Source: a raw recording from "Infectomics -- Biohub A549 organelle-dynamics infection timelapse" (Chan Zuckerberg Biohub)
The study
The archive films live A549 human lung adenocarcinoma cells carrying fluorescent reporters, by light-sheet and label-free microscopy, with or without virus. With this marker there are 45 dengue fields (five wells) and 9 uninfected fields (one well). Fields of one well can overlap and are not independent replicates.

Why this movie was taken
It is one field of the dengue set (MOI 5), not chosen for what it shows; it may be uneventful. Left: fluorescence, green = G3BP1 (cytosolic; gathers in stress granules), magenta = pAL40, a viral infection reporter. The record does not explain pAL40; from general knowledge, flavivirus sensors of this kind are anchored in the endoplasmic reticulum and move into the nucleus if the viral protease cuts them. Right: label-free phase, one plane, same field. 67 frames, 30 min apart, 5 to 38 h after infection (taking the archive's 'hours post perturbation' as the first frame); 0.227 µm per pixel. Frame 42 is empty and black. Fluorescence is a projection that may miss part of the cell depth, with gamma 0.7 and fixed contrast; bright parts can saturate. Bleaching, drift and focus are uncorrected.

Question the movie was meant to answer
Do the distributions of G3BP1 and the infection reporter, and the cells' shape and number, change over this period, and if so when and in which cells?

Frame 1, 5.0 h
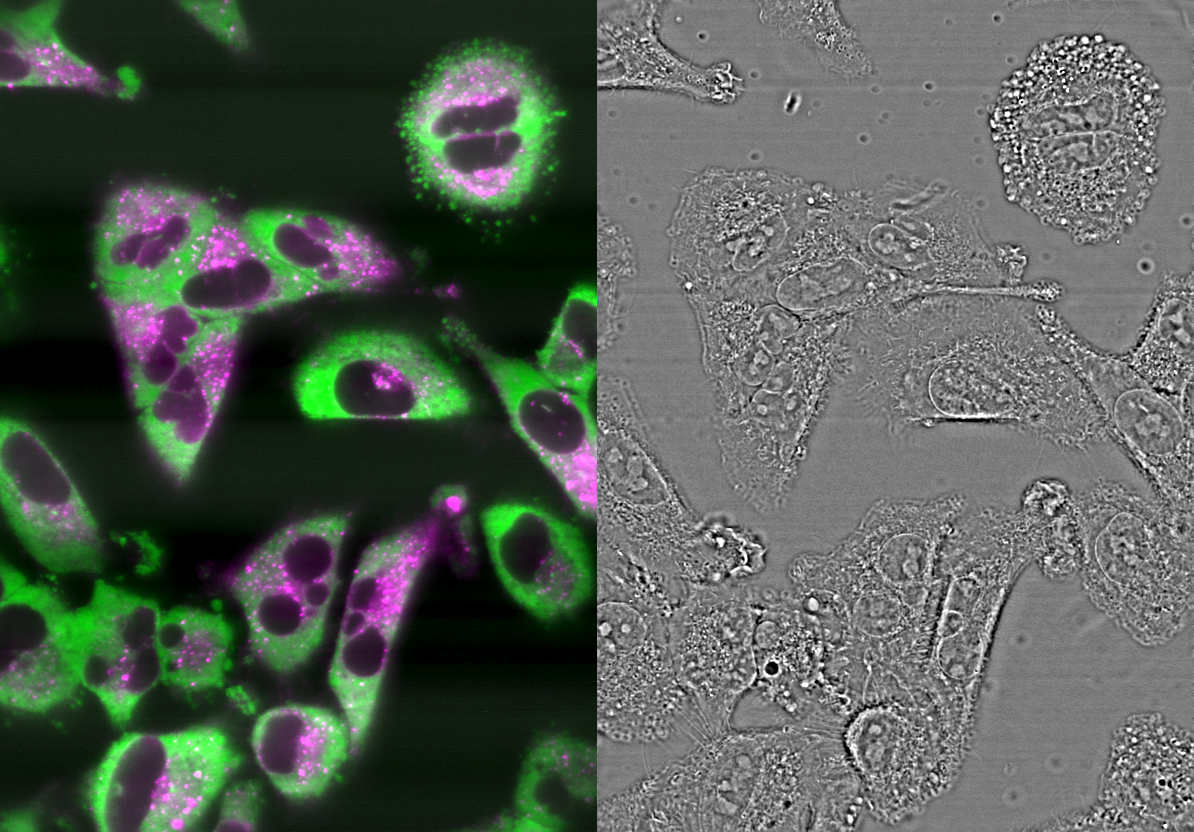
These are A549 lung epithelial cells five hours into exposure to dengue virus, and as yet they show no clear response. G3BP1, an RNA-binding protein, normally stays dispersed in the cytosol. When translation initiation stalls, it condenses with untranslated mRNA into stress granules, a response that flaviviruses often suppress; in other cells dengue needed VCP to be inhibited before granules formed (PMC8857493). Dengue translates its genome on the ER as one polyprotein, which the viral NS2B-NS3 protease helps cut. If pAL40 is a substrate of that protease, its release into the nucleus would report viral translation in individual cells.

Here G3BP1 fills the cytoplasm smoothly and is excluded from nuclei, with no convincing granules. pAL40 is cytoplasmic, clustered beside nuclei in many bright puncta as well as a hazier pool. Those puncta may be reporter aggregates or lysosomal material rather than ordinary ER. Nuclei hold only about 0.6 times the pAL40 of the cytoplasm around them, so there is no sign of cleavage, as expected this early, when little viral protein has probably accumulated.

The population is already uneven: reporter levels differ between cells, and several cells have lobed or multiple nuclei, suggesting earlier faulty divisions. One large, rounded, blebbing body holds two parallel lobed nuclei, each with its own pAL40 cluster on the outer side. It is either a binucleate cell or two closely apposed cells; the intact nuclei argue against mitosis. Most others are spread and attached.

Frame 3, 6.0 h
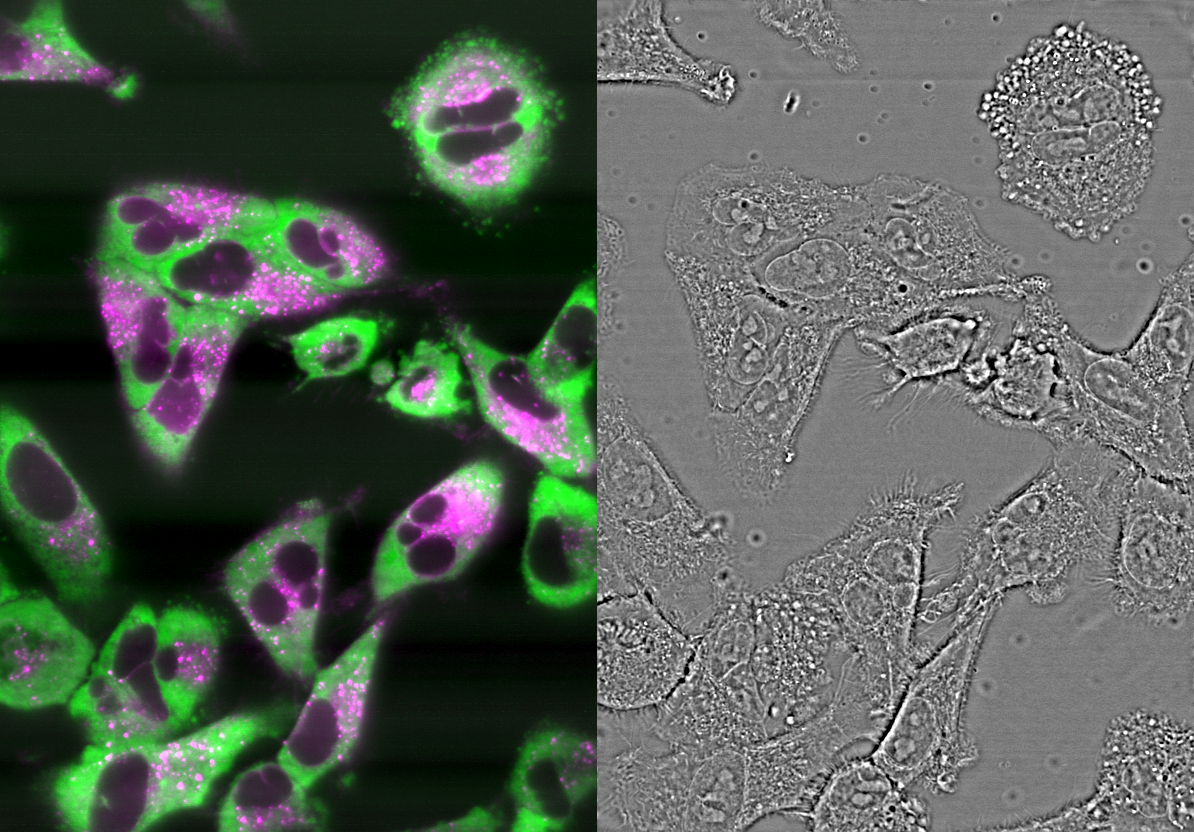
A cell in the middle of the field divides within this hour, so at least some exposed cells can still cycle. At 5.0 h it was spread with an intact nucleus; by 5.5 h it had rounded up on radiating retraction fibres. G3BP1 and pAL40 puncta then occupied most of the cell around a dark, probably chromosomal, zone, as expected once the nuclear envelope opens. By 6.0 h two small daughters are respreading and still blebbing, with small nuclei re-forming. pAL40 over one daughter's nuclear region is probably clustered or trapped reporter after division, not evidence of viral cleavage.

The large blebbing body with paired nuclei has not progressed, and both nuclei stay intact, so it is in interphase, whether as one binucleate cell or as two apposed cells.

Elsewhere, a multinucleate cell pulls in its long tail and becomes compact, consistent with ordinary migration. G3BP1 remains diffuse without clear granules, and most nuclei still exclude pAL40, giving no visible infection response.

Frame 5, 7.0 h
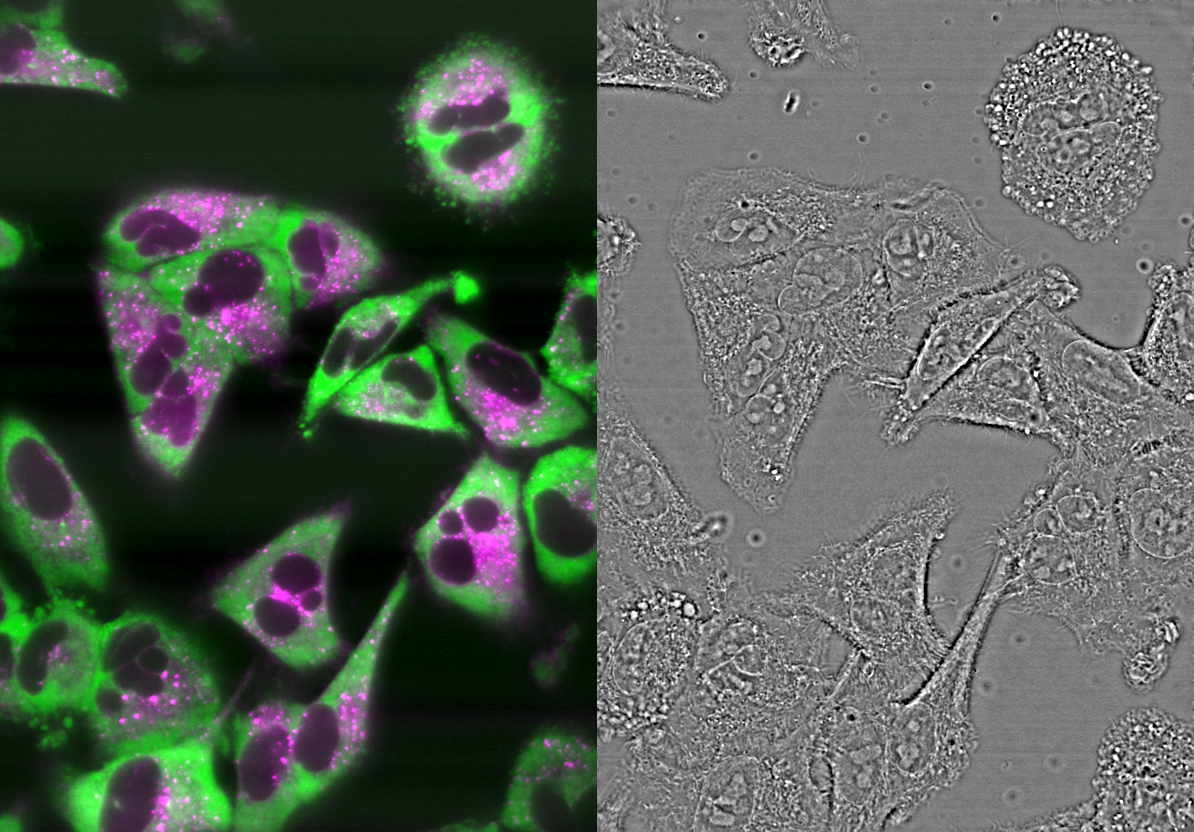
The two daughters of the central division complete mitotic exit and return to interphase form. Their nuclei have expanded by 6.5 h and exclude G3BP1, and by 7.0 h both cells have flattened against the substrate, one elongated with a G3BP1-filled knob on its trailing process. pAL40 now lies outside their nuclei, so the earlier signal over one nuclear region was transient, which fits post-mitotic clustering rather than viral cleavage.

A second cell, at the left edge, probably divides too: it was rounded without a clear nucleus at 6.0 h, appears as two small round cells at 6.5 h, and is blebbing and respreading with a re-formed, lobed nucleus at 7.0 h.

A multinucleate cell advances a ruffling lamella and separates from its spindle-shaped neighbour. Its pAL40 stays gathered between and beside its nuclei, probably around the centrosome and Golgi. G3BP1 remains diffuse, and the faint reporter haze over some clustered nuclei has not clearly risen, so infection is still not evident.

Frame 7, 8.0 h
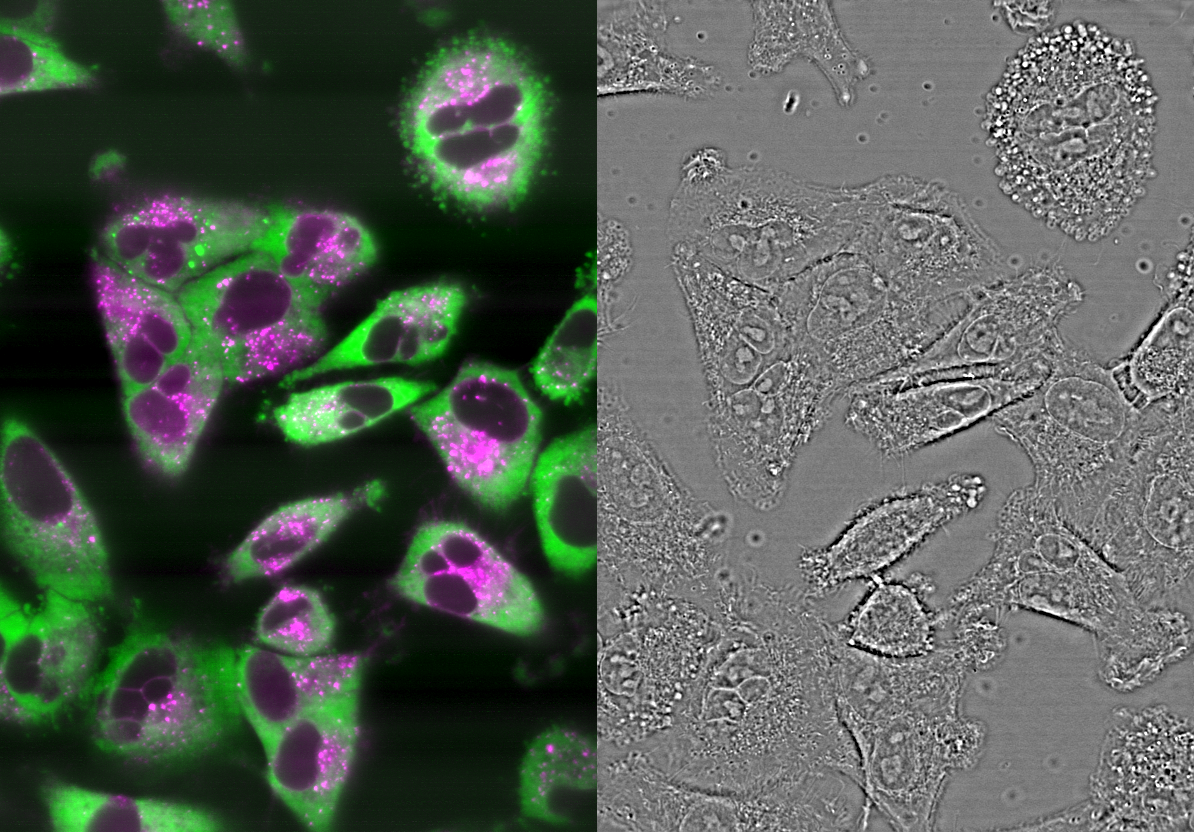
A multinucleate cell in the middle of the field divides, which shows that a cell with several nuclei can still enter mitosis and split. At 7.0 h it was spread, with pAL40 packed between its nuclei. By 7.5 h it is a sphere on retraction fibres, its separate nuclei gone and its pAL40 puncta scattered, as expected after envelope breakdown. By 8.0 h two daughters sit side by side, one already elongating and the other still round. Their nuclei are still re-forming among reporter puncta, so it is too early to say how the parent's several nuclei were shared out. pAL40 over the elongated daughter's nucleus again fits post-mitotic clustering.

The earlier daughters continue to spread, and one now has a large and a small nucleus, possibly from uneven chromosome segregation. The spindle-shaped cell has withdrawn its long process, leaving thin fibres.

A few G3BP1-bright puncta appear in one cell of the upper cluster. They could be early granules or overlying debris. Most nuclei still exclude pAL40.

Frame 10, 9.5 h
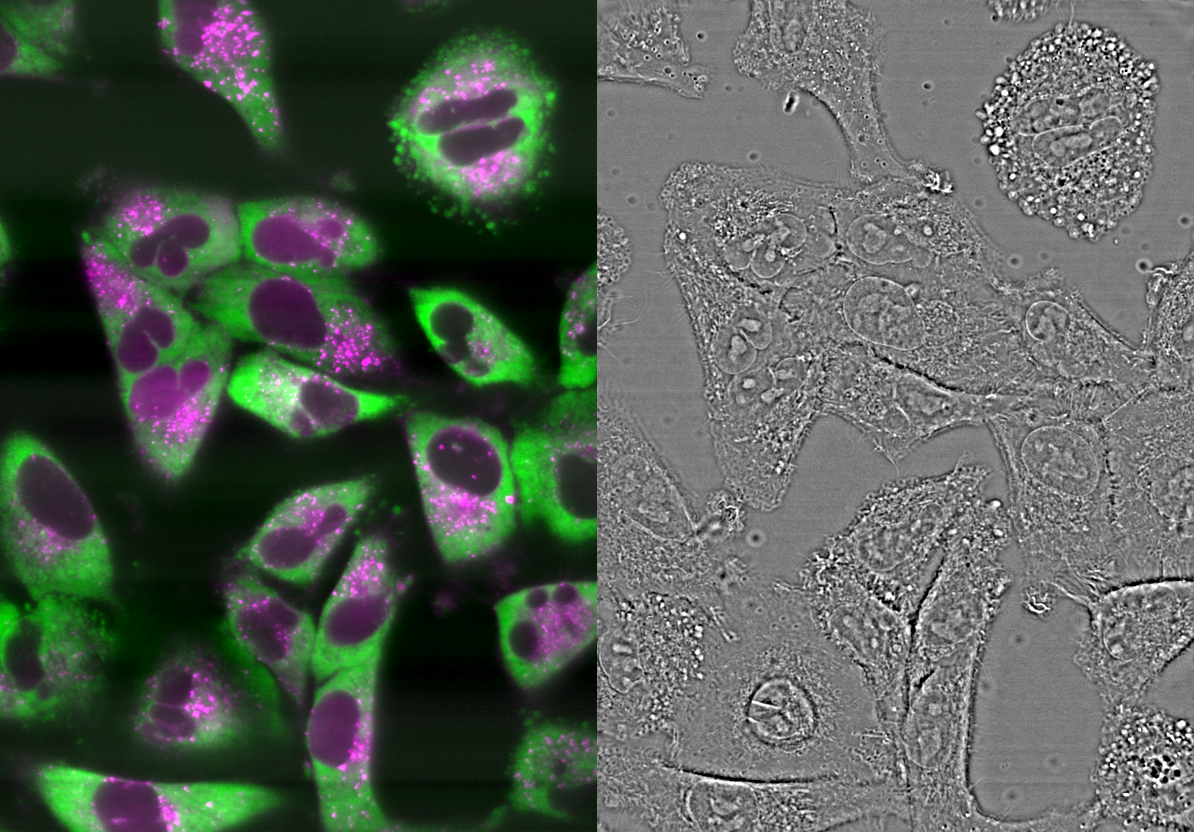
The daughters of the multinucleate cell leave mitosis and flatten beside each other, with pAL40 returning to the cytoplasm and their nuclei darkening, which again argues against cleavage as the cause of the earlier overlap. By 9.0 h the elongated daughter shows a large and a small nuclear lobe or nucleus, so segregation or nuclear reassembly was probably uneven.

One of the earlier daughters contracts to a compact, rounded form at 8.5 h and then elongates again. Its nuclei stay visible throughout, so this is a shape change during migration rather than another mitosis. Its neighbour draws up against the upper cluster.

The G3BP1-bright puncta in that cluster are still there at 9.0 h and gone by 9.5 h. A brief, small condensation or passing debris would both fit. In the cluster's lowest cell, the diffuse pAL40 over the lobed nucleus looks stronger, and the nucleus of the cluster's upper right-hand cell has begun to fill too. This could be early nuclear entry, or a change in cell thickness or overlap; most nuclei remain dark, so infection is not established.

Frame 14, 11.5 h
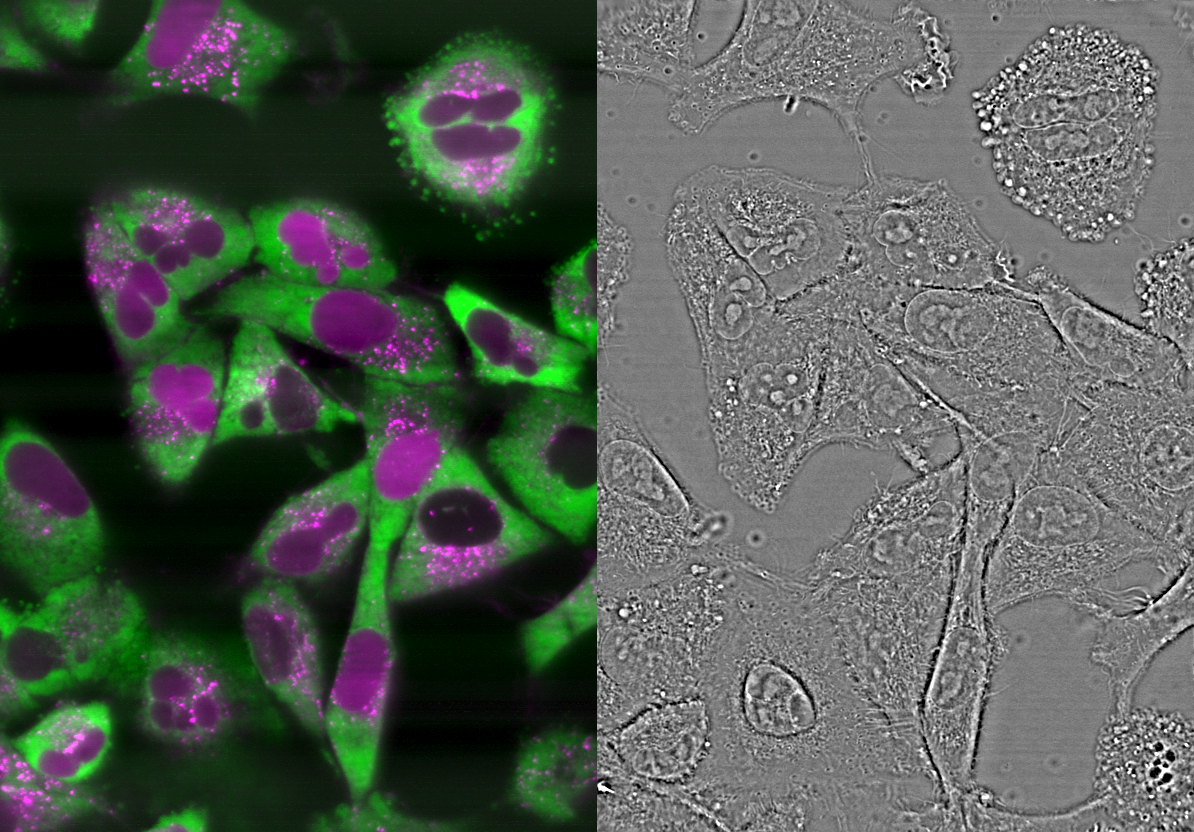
Several cells now move pAL40 into their nuclei, the first persuasive sign here that the viral protease may be active. In the cluster's lowest cell, the lobed nucleus fills progressively from 9.5 to 11.5 h while the cytoplasmic puncta beside it thin out, supporting early nuclear entry over a thickness effect. The cluster's upper cell with several nuclear lobes follows the same course, and nuclear signal also rises in the large oval nucleus below it and in two elongated cells lying end to end. By 11.5 h nearly half of the nuclei that could be measured hold clearly more pAL40 than their cytoplasm. These nuclei stay intact throughout, so mitotic mixing does not explain the rise; cleavage of the ER-anchored reporter probably does. Adjacent nuclei remain dark, as do those of the big blebbing pair, so onset is uneven, perhaps reflecting viral dose or entry time.

The upper elongated cell migrates between its neighbours, stretching a G3BP1-filled neck behind it. G3BP1 stays diffuse without clear granules, so these cells show no visible stress-granule response. A cell at the lower left rounds by 10.5 h and probably divides.

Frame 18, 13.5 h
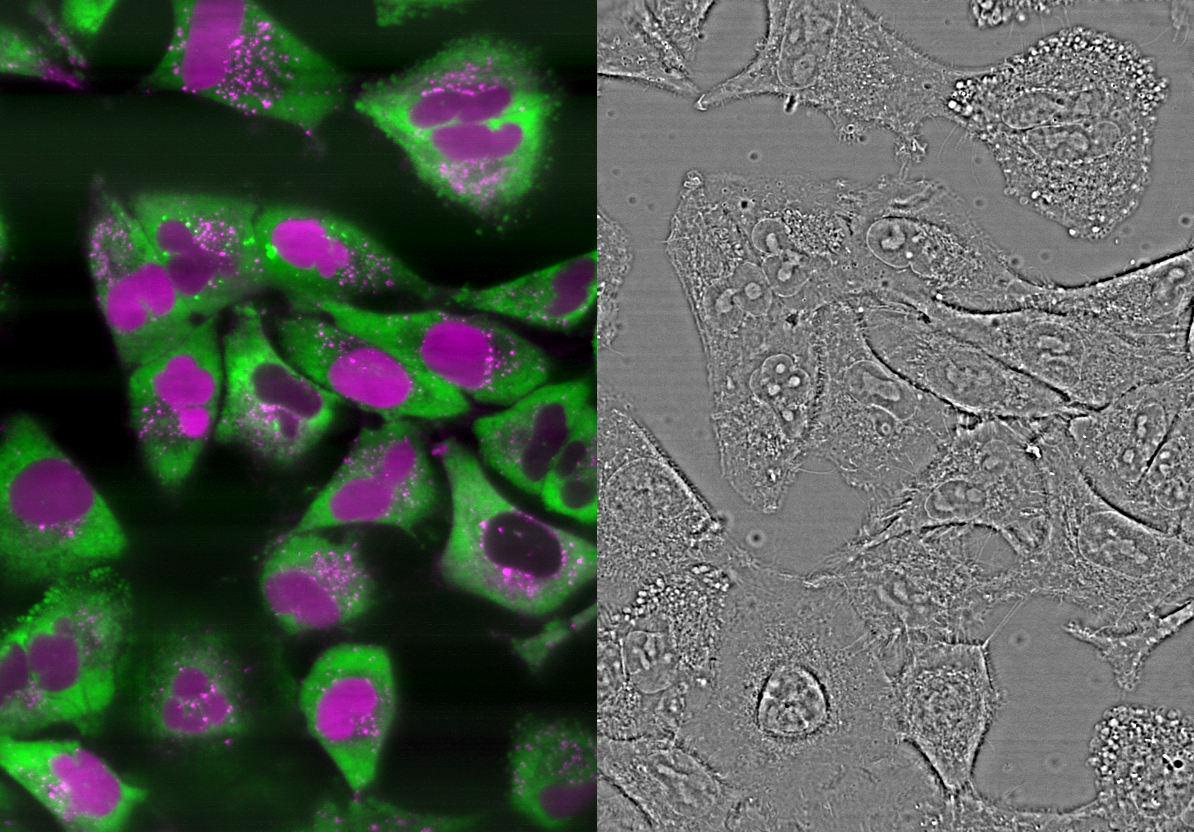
Viral protease activity probably spreads through much of the population. pAL40 keeps rising in the nuclei already positive, and it now also fills the paired nuclei at the cluster's left edge, a lobed nucleus in the central group and the cells at the left edge and lower left. Cytoplasmic puncta thin out in several of these cells, as expected if cleaved reporter moves into the nucleus. The big blebbing pair's nuclei brighten only modestly. One central cell keeps a nearly black nucleus ringed by puncta, and its micronucleated neighbour stays dim, so a field-wide signal change cannot explain the rise.

A right-edge cell with a dark nucleus rounds by 12.5 h and yields two daughters by 13.0 h. Both re-form dark nuclei, so division alone did not leave reporter there.

The upper elongated cell retracts its neck and settles below the oval-nucleus cell, while its former partner, at the bottom of the field, becomes compact; both remain motile despite strong nuclear reporter.

G3BP1 stays mostly diffuse, but a few bright puncta appear beside the nucleus of the cluster's upper positive cell by 13.5 h, possibly stress granules.

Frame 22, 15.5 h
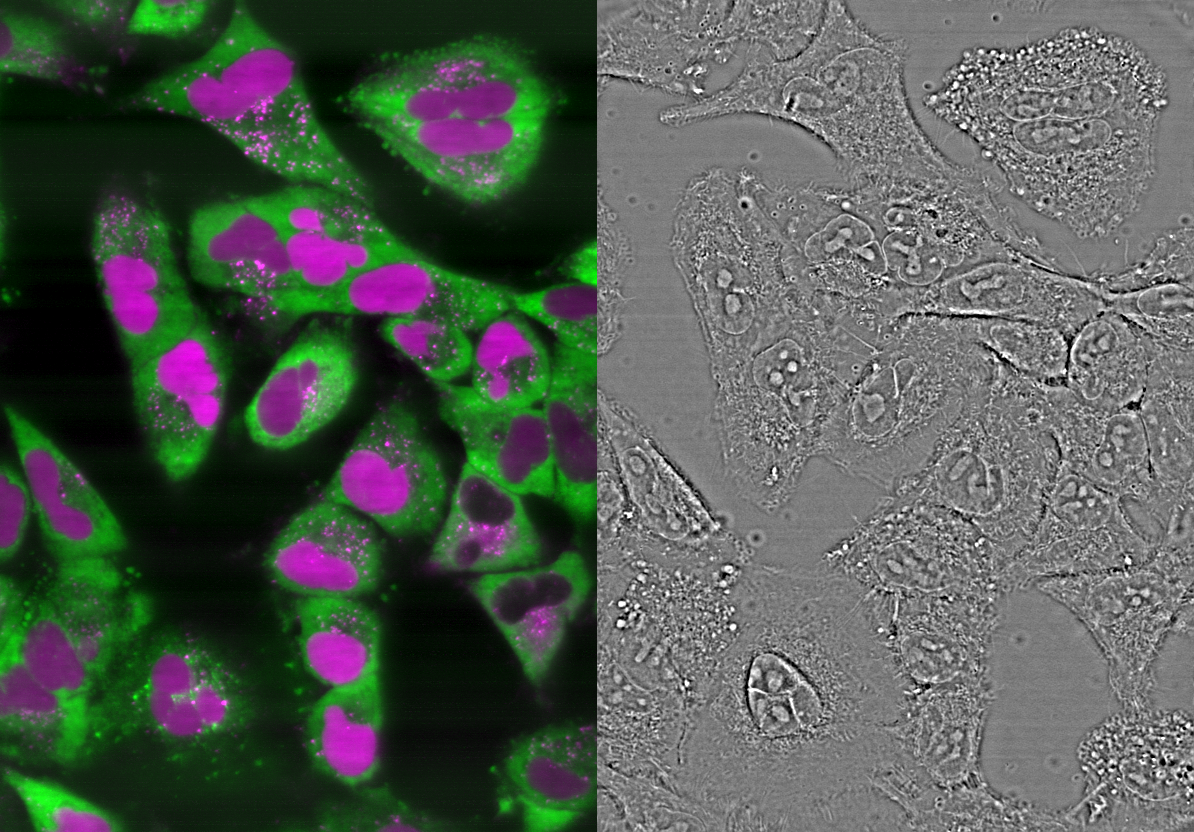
Four cells enter mitosis almost together and so test the reporter. Three had pAL40-positive nuclei: the left-edge cell, the bottom cell (the upper elongated cell's former partner) and the cluster's oval-nucleus cell. All are rounded or rounding by 14.0 h, with the nuclear reporter dispersed through the cell. Their daughters refill their re-formed nuclei by 14.5 to 15.0 h, as expected if cleaved, soluble pAL40 is re-imported. The fourth, the central dark-nucleus cell, mixes its contents in the same way, yet both daughters exclude pAL40, probably because their reporter is still uncut and membrane-bound. Reporter-positive cells can therefore still divide. Each dark daughter has two nuclei or lobes, suggesting faulty segregation.

Nuclear pAL40 also rises in the micronucleated cell and, more weakly, in the once-dark pair at the right edge, so protease activity probably continues to spread.

G3BP1 remains mainly diffuse. The upper positive cell's puncta dwindle after 14.0 h and are gone by 15.5 h, so any condensation there was brief.

